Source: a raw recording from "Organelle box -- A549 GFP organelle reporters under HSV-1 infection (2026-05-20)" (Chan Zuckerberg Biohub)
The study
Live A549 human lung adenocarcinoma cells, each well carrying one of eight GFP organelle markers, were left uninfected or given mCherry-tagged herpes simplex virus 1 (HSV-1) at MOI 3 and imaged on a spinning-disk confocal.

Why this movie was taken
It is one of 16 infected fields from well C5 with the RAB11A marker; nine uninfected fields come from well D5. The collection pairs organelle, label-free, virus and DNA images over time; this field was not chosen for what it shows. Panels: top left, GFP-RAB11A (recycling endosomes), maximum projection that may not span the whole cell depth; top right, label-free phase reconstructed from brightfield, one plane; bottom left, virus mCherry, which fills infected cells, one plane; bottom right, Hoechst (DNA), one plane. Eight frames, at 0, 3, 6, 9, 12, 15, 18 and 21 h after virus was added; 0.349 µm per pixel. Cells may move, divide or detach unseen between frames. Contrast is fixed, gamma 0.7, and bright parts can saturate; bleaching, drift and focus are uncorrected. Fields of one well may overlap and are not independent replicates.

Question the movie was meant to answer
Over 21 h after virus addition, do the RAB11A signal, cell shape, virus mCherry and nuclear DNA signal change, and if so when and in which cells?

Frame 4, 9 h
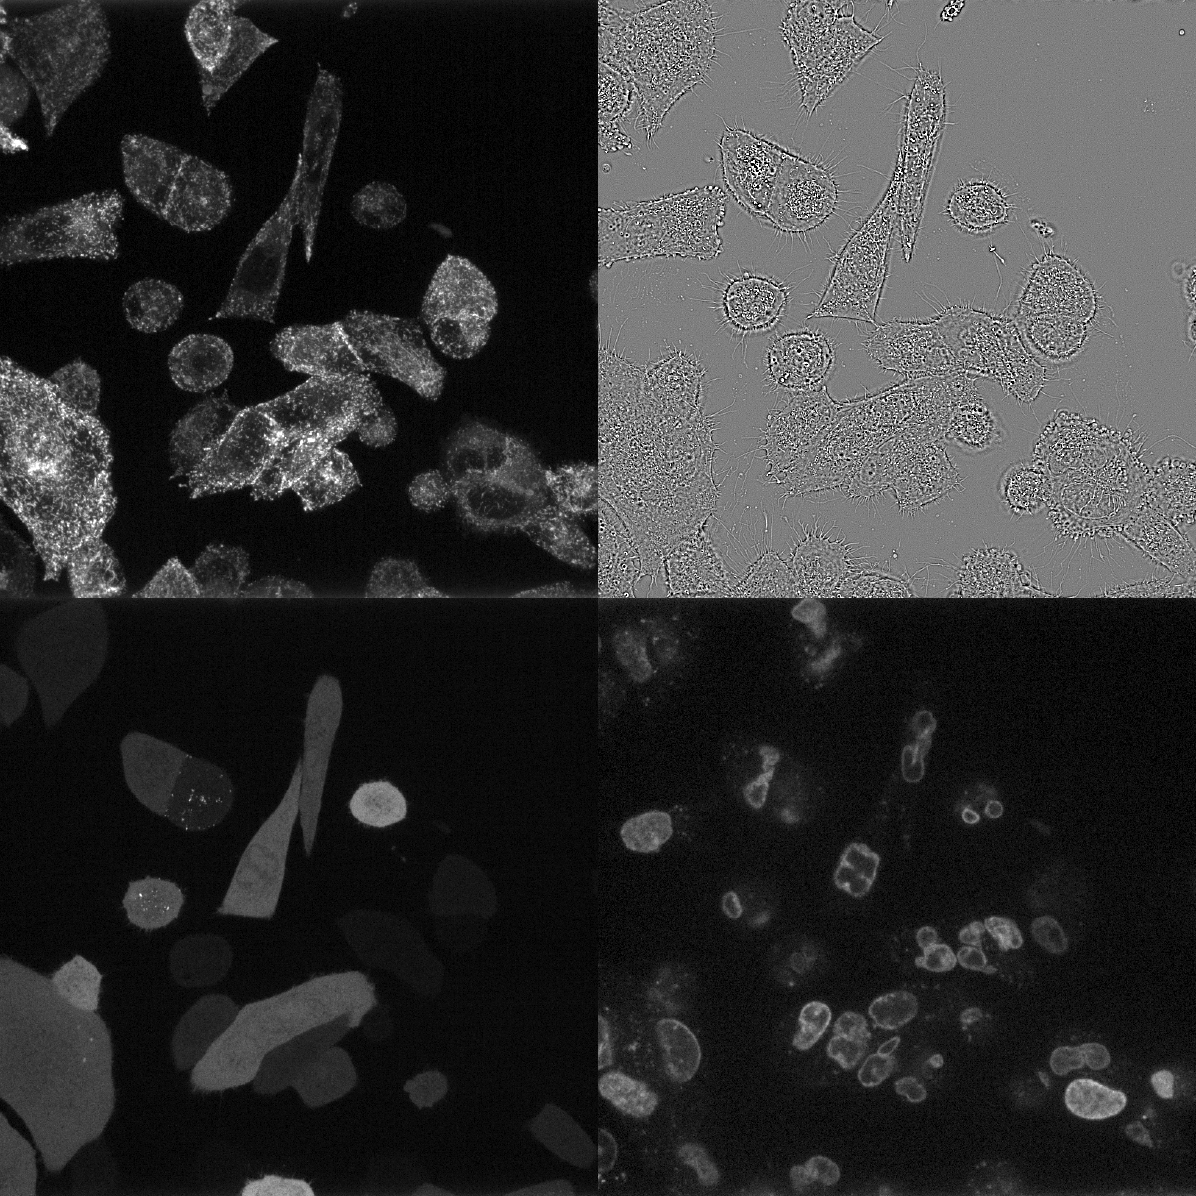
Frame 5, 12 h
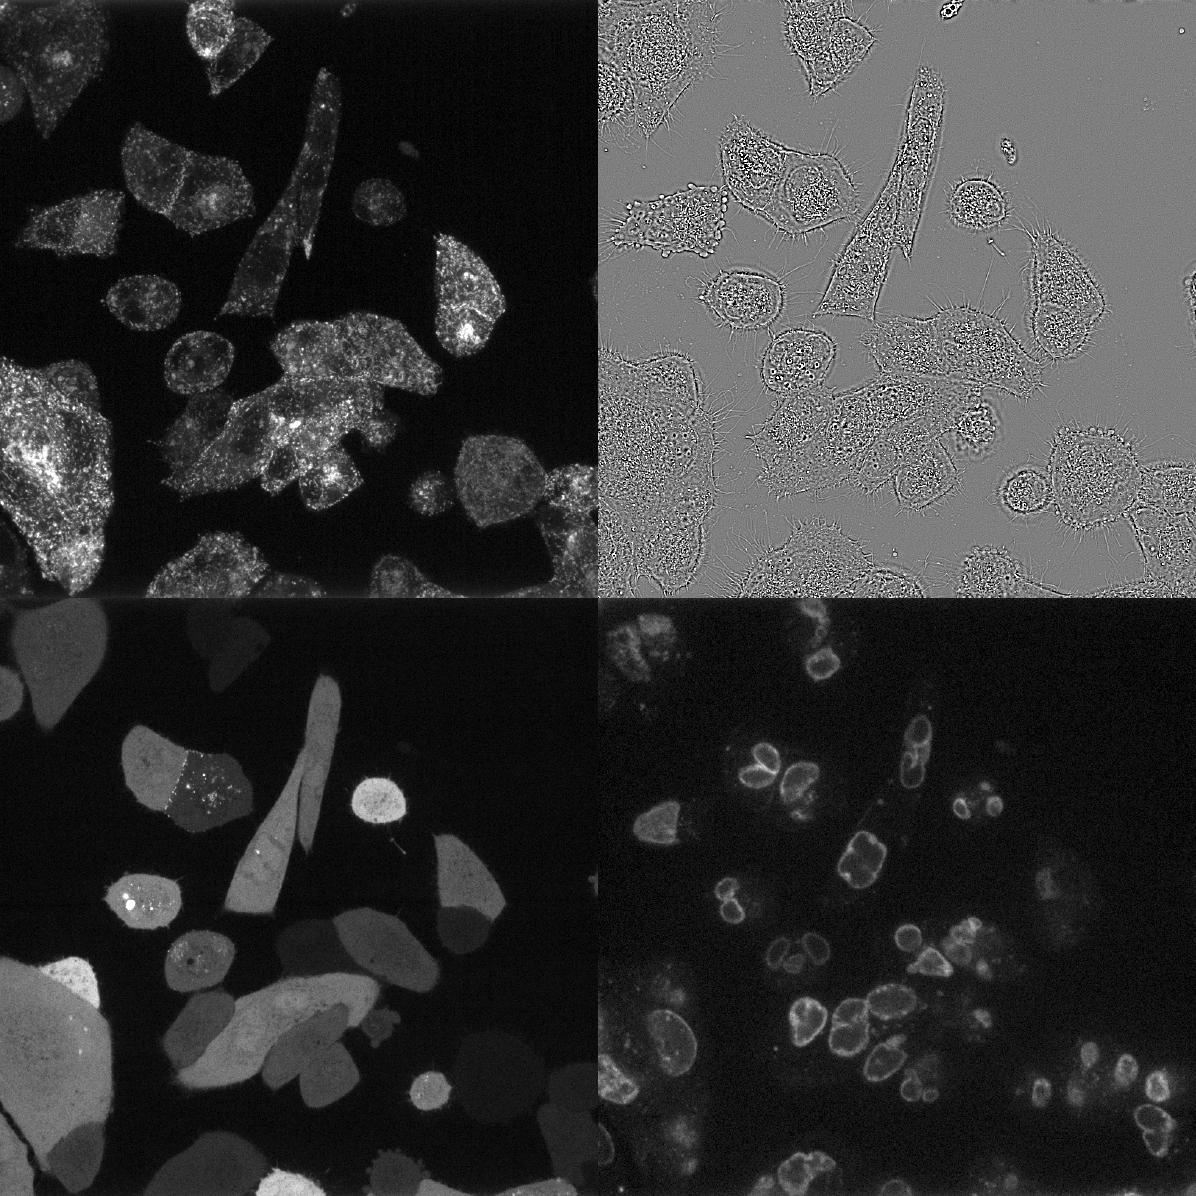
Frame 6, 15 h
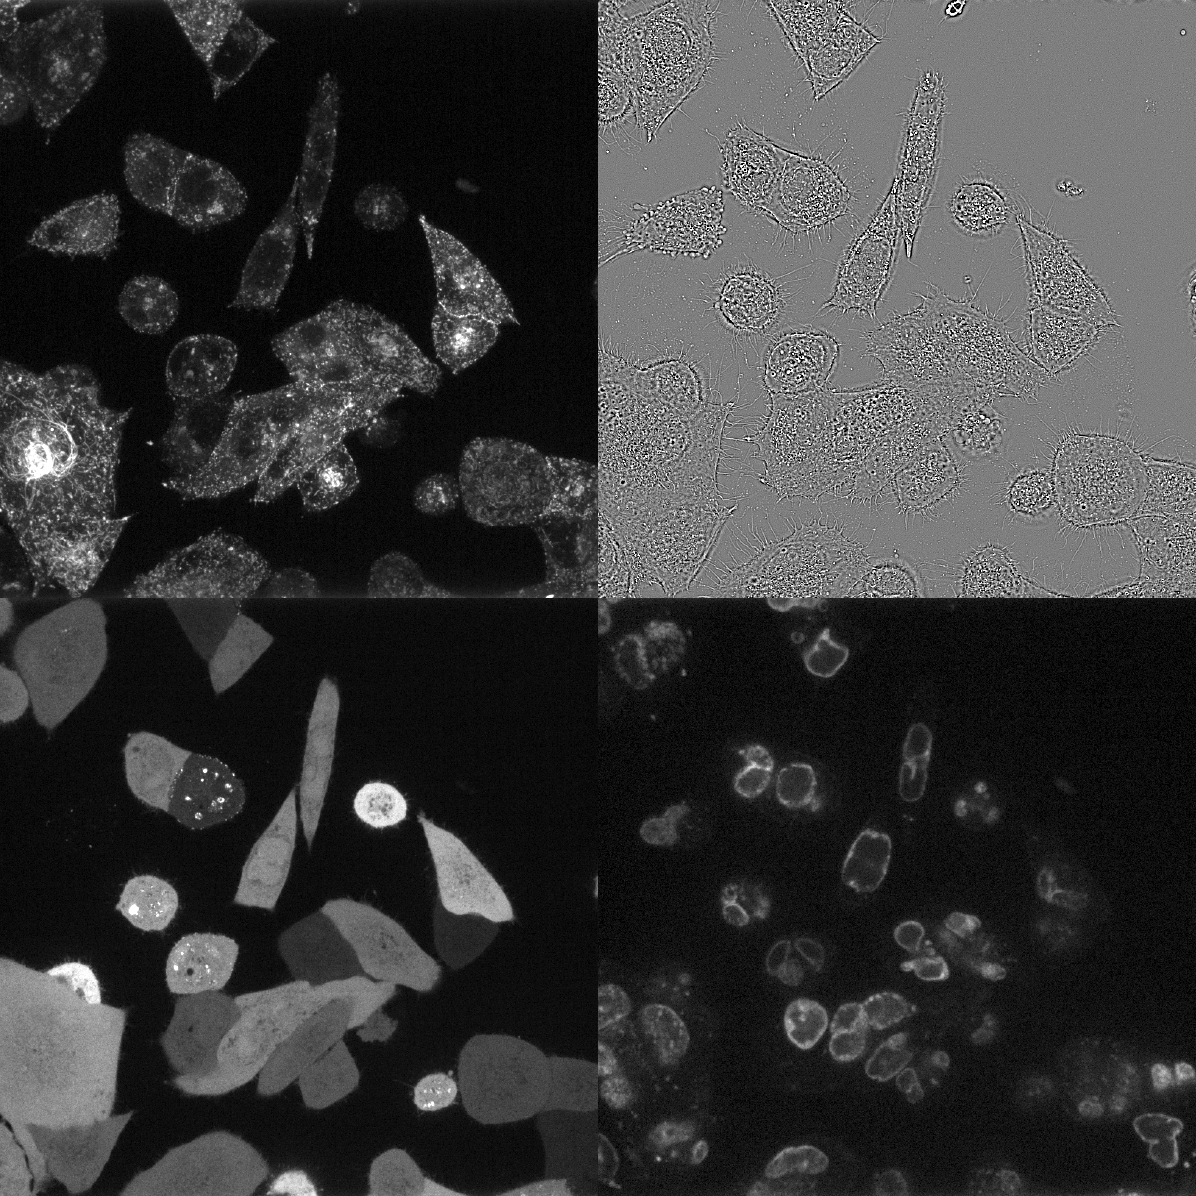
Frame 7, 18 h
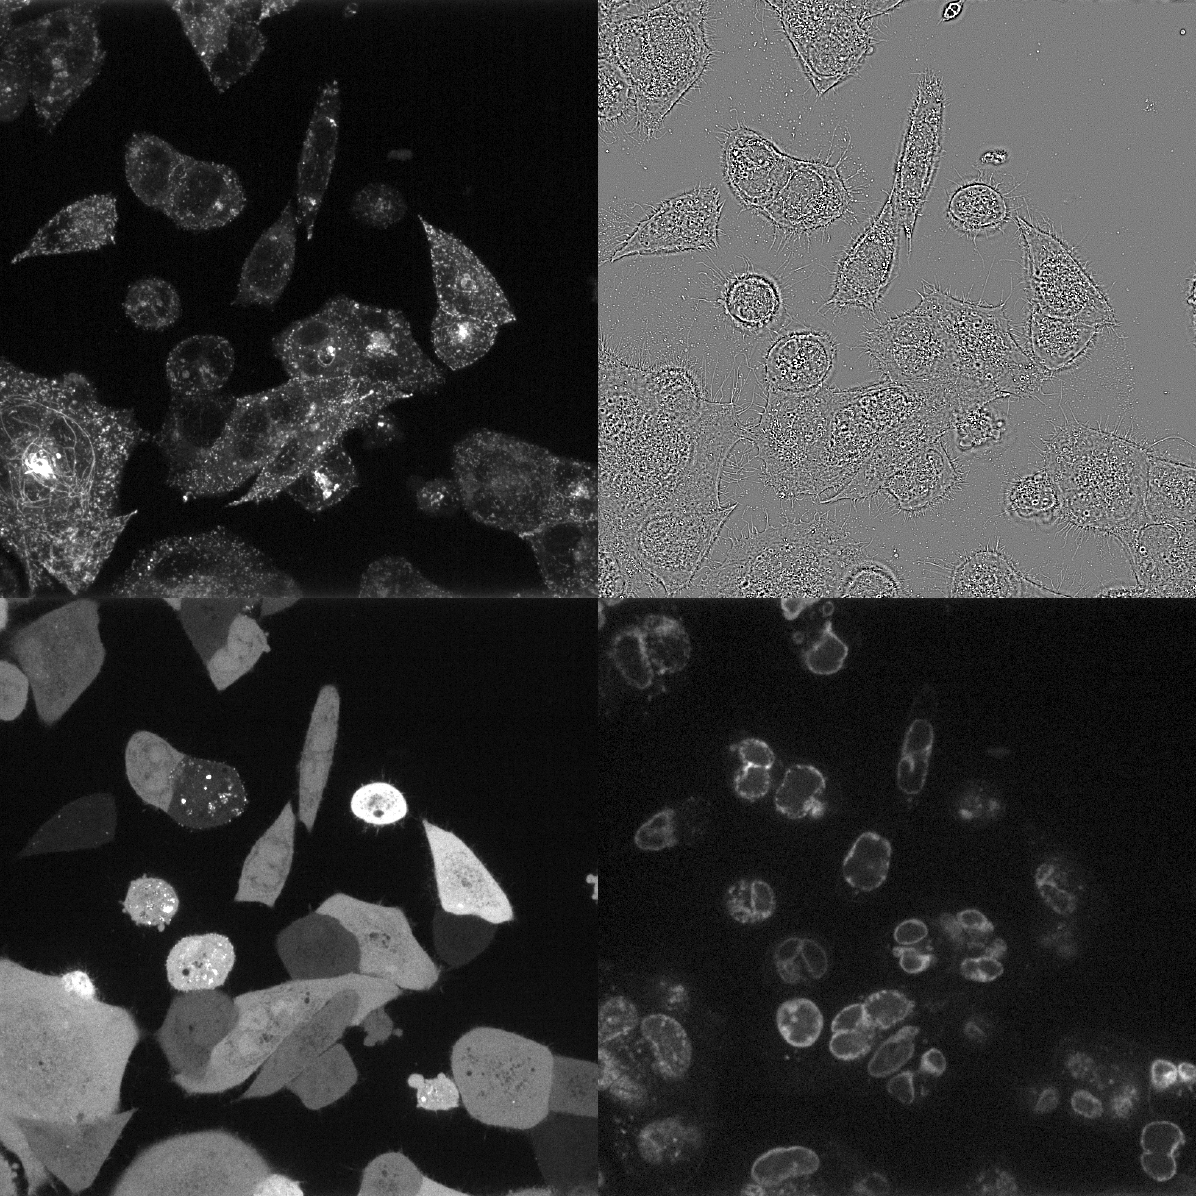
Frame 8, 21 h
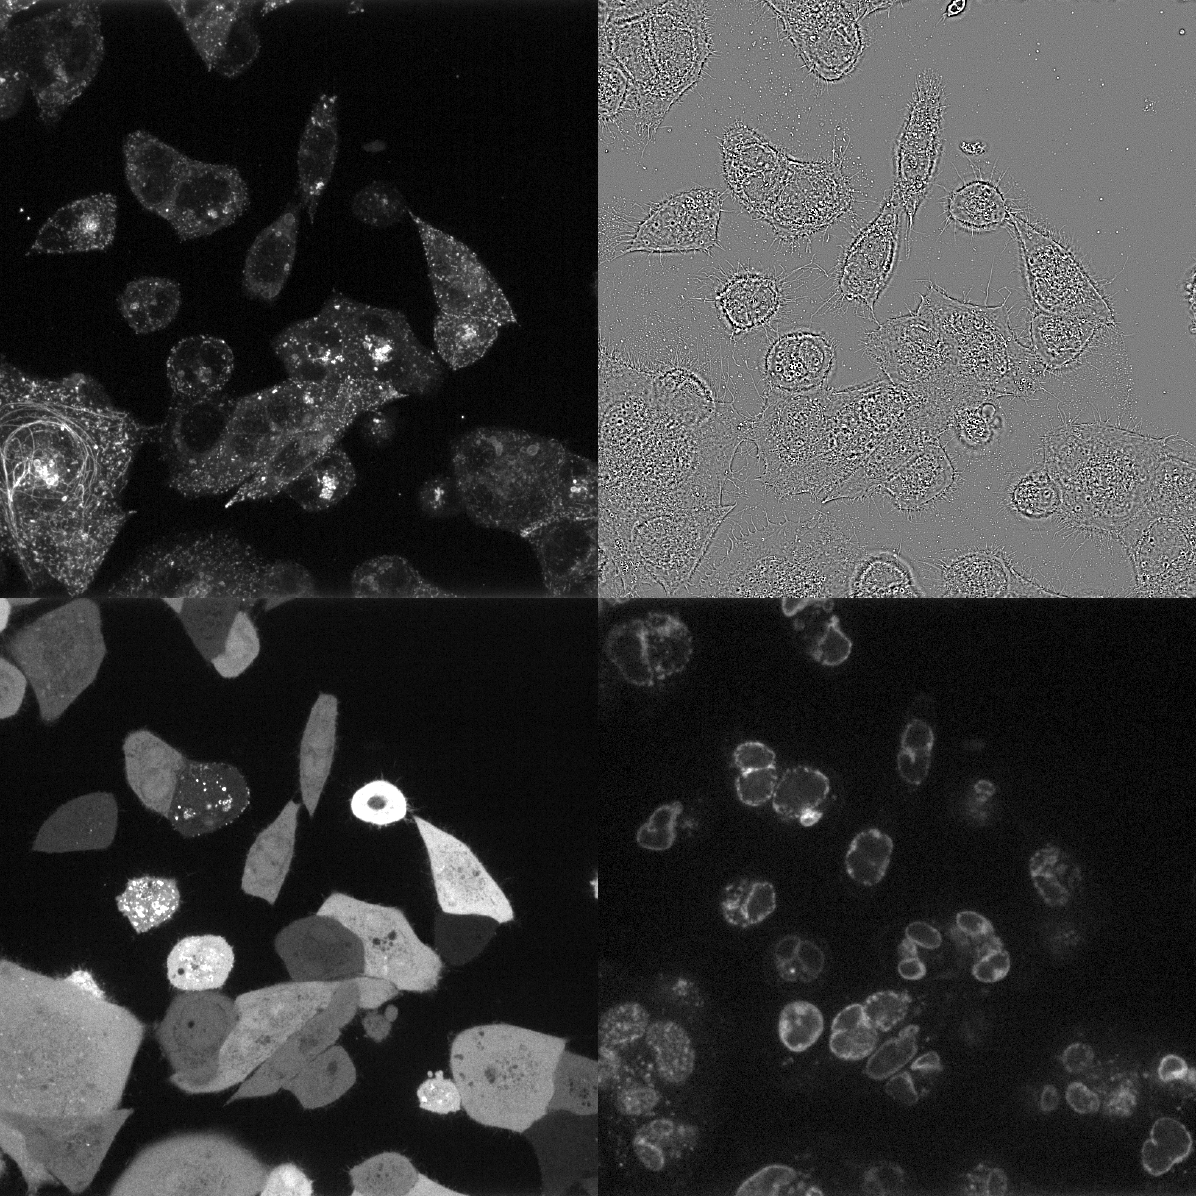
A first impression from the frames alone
Bright, growing, sometimes ring-shaped mCherry bodies in a cell whose cytoplasm stays dim. Seen: from 9 h this cell holds mCherry puncta. By 15 h they become fewer, larger bodies, some ring-shaped, and they persist to 21 h while the diffuse cytoplasmic signal stays well below its neighbour's. If the bodies were only aggregates of its own reporter, brighter cells should show more of them, yet several brighter cells are nearly smooth. Inference: the cell may take up mCherry-containing material (virions, L-particles or debris) into endosomes that fuse, or send its own reporter into acid-resistant lysosomes or autophagosomes. mCherry resists lysosomal acid, so such bodies could accumulate there. A ring would fit signal at the membrane or rim of a swollen endosome.

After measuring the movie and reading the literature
Bright viral-reporter bodies in some infected cells
From 9 hours, some herpes-infected cells, dim or bright, gather the virus's red reporter into bright spots that hold a growing share of it; where the spots come from, and whether some lie inside the nucleus, is not settled.

What could not be tested comes first: the record does not name the mCherry construct, and there is no capsid, tegument or lysosome marker. The cause of the bodies is therefore open.

The bodies themselves are real. In the dimmer cell of the pair they are absent to 6 h and clear at 9 h; by 21 h they hold 38% of its mCherry, up from 14%. Median area rises from about 1.5 to 2.5 µm2. They grow but do not become fewer after 12 h. All four infected fields opened gain such spots from 9 h (32-57 per field, rising to 47-196), while two uninfected fields give one spot in 16 frames. The infected fields share one well and may overlap.

About 27 of 114 segmented regions at 12 h and 39 of 125 at 15 h have five or more bodies; segmentation is imperfect, so these are approximate. Body number is unrelated to diffuse mCherry with a relative threshold (rho 0.13 and 0.12) but correlates with an absolute one (rho 0.52). The first reader's argument against simple self-aggregation thus has only conditional support.

I had taken the bodies over nuclei as evidence of nuclear assembly. A direct count does not show enrichment: 3 of 22 and 7 of 26 in the target, and 15/41, 25/73 and 6/35 in two other cells, none significant. They are not depleted either. The low GFP there equals that of the nucleus in general. Of three ring candidates one matches a RAB11A ring, and GFP overlap exceeds chance only at 9 h.

I still prefer, at about 50%, the cell's own viral product assembling or clumping. Tagged-VP26 viruses give dots, aggregates and particles at edges and contacts, and HSV-1 uses Rab11-dependent membranes. Lysosomal or autophagic storage (25%) is live, since mCherry alone forms LC3-positive puncta. Uptake as main source (18%) is weakened by near-absence of extracellular specks, but one mCherry-dark cell carried five puncta before turning red.

Imaging limits: mCherry is one plane and GFP a maximum projection, so overlap can be false and single-plane counts change with focus. At 9 h the target's nucleus is out of focus, so the order of nuclear and cytoplasmic bodies cannot be read. The 8-bit, gamma-coded display saturates late peaks. None of these would create spots confined to infected fields.

Nearest known work is PMC3432071. What remains is a caution that this reporter does not merely fill cells.

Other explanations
1. Own reporter in lysosomes or autophagosomes, about 25%. For: mCherry alone forms LC3-positive puncta; growth and persistence fit. Against: bodies not depleted over nuclei; outline puncta; some equally bright cells have few. No marker here.
2. Uptake of mCherry particles or debris as the main source, about 18%. For: one mCherry-dark cell had 5 puncta at 15 h and became diffusely red by 18 h; 8 spots in mCherry-dark cell area of C5_4 at 9 h against 0 on empty substrate; early GFP overlap; one ring match. Against: 0-2 extracellular specks per field at 9-12 h; the target's neighbour has almost no bodies. Particles dimmer than the detection limit are not excluded, nor is expression just below detection in the 'dark' cells.
3. Aggregation driven only by reporter amount, about 5% as the sole cause. Against: no relation to diffuse level with relative threshold. For: rho 0.52 with absolute threshold.
4. Imaging artefact (hot pixels, bleed-through, autofluorescence), under 2%: two uninfected fields have 1 spot in 16 frames.

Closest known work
Nearest: PMC3432071 (opened). Tagged VP26 makes nuclear aggregates and cytoplasmic capsid dots depending on tag, cell type and time. Same: compact bodies and dots, cell-to-cell differences. Differs: known capsid fusion, truly nuclear by staining and EM, other cells, no RAB11A. Left as new: only the description in A549 RAB11A live cells with an unnamed reporter.
PMC10883806 (opened): mRFP-VP26 particles gather at cell edges and contacts of live cells; known construct, individual particles.
PMC12716837 (opened): eYFP-VP26 and gM-mCherry at juxtanuclear assembly sites and vesicles in U2OS.
PMC8262985 (opened): HSV-1 envelopment uses recycling endosomes and Rab11.
PMC13399571 (opened): mCherry alone forms LC3-positive puncta in HeLa and HepG2, without virus.
PMC6570482, PMC10374626 (openings only): cell-to-cell variation in HSV-1 infection.

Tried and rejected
Automatic target masks failed and were replaced by a hand-drawn contact line. Automatic nuclear masks were poor (14-17% of body pixels in 11-13% of area) and are not used. The circular 12 h nucleus in a check was misplaced. In a check the two C5_3 outlines were misplaced and are excluded. My first draft leaned on GFP-free nuclear bodies as evidence of nuclear location; random nuclear pixels have equally low GFP (-0.001 against -0.003 at 15 h), so that argues only against RAB11A on those bodies. Searches for mixed or cleaved reporter stocks gave no direct match.

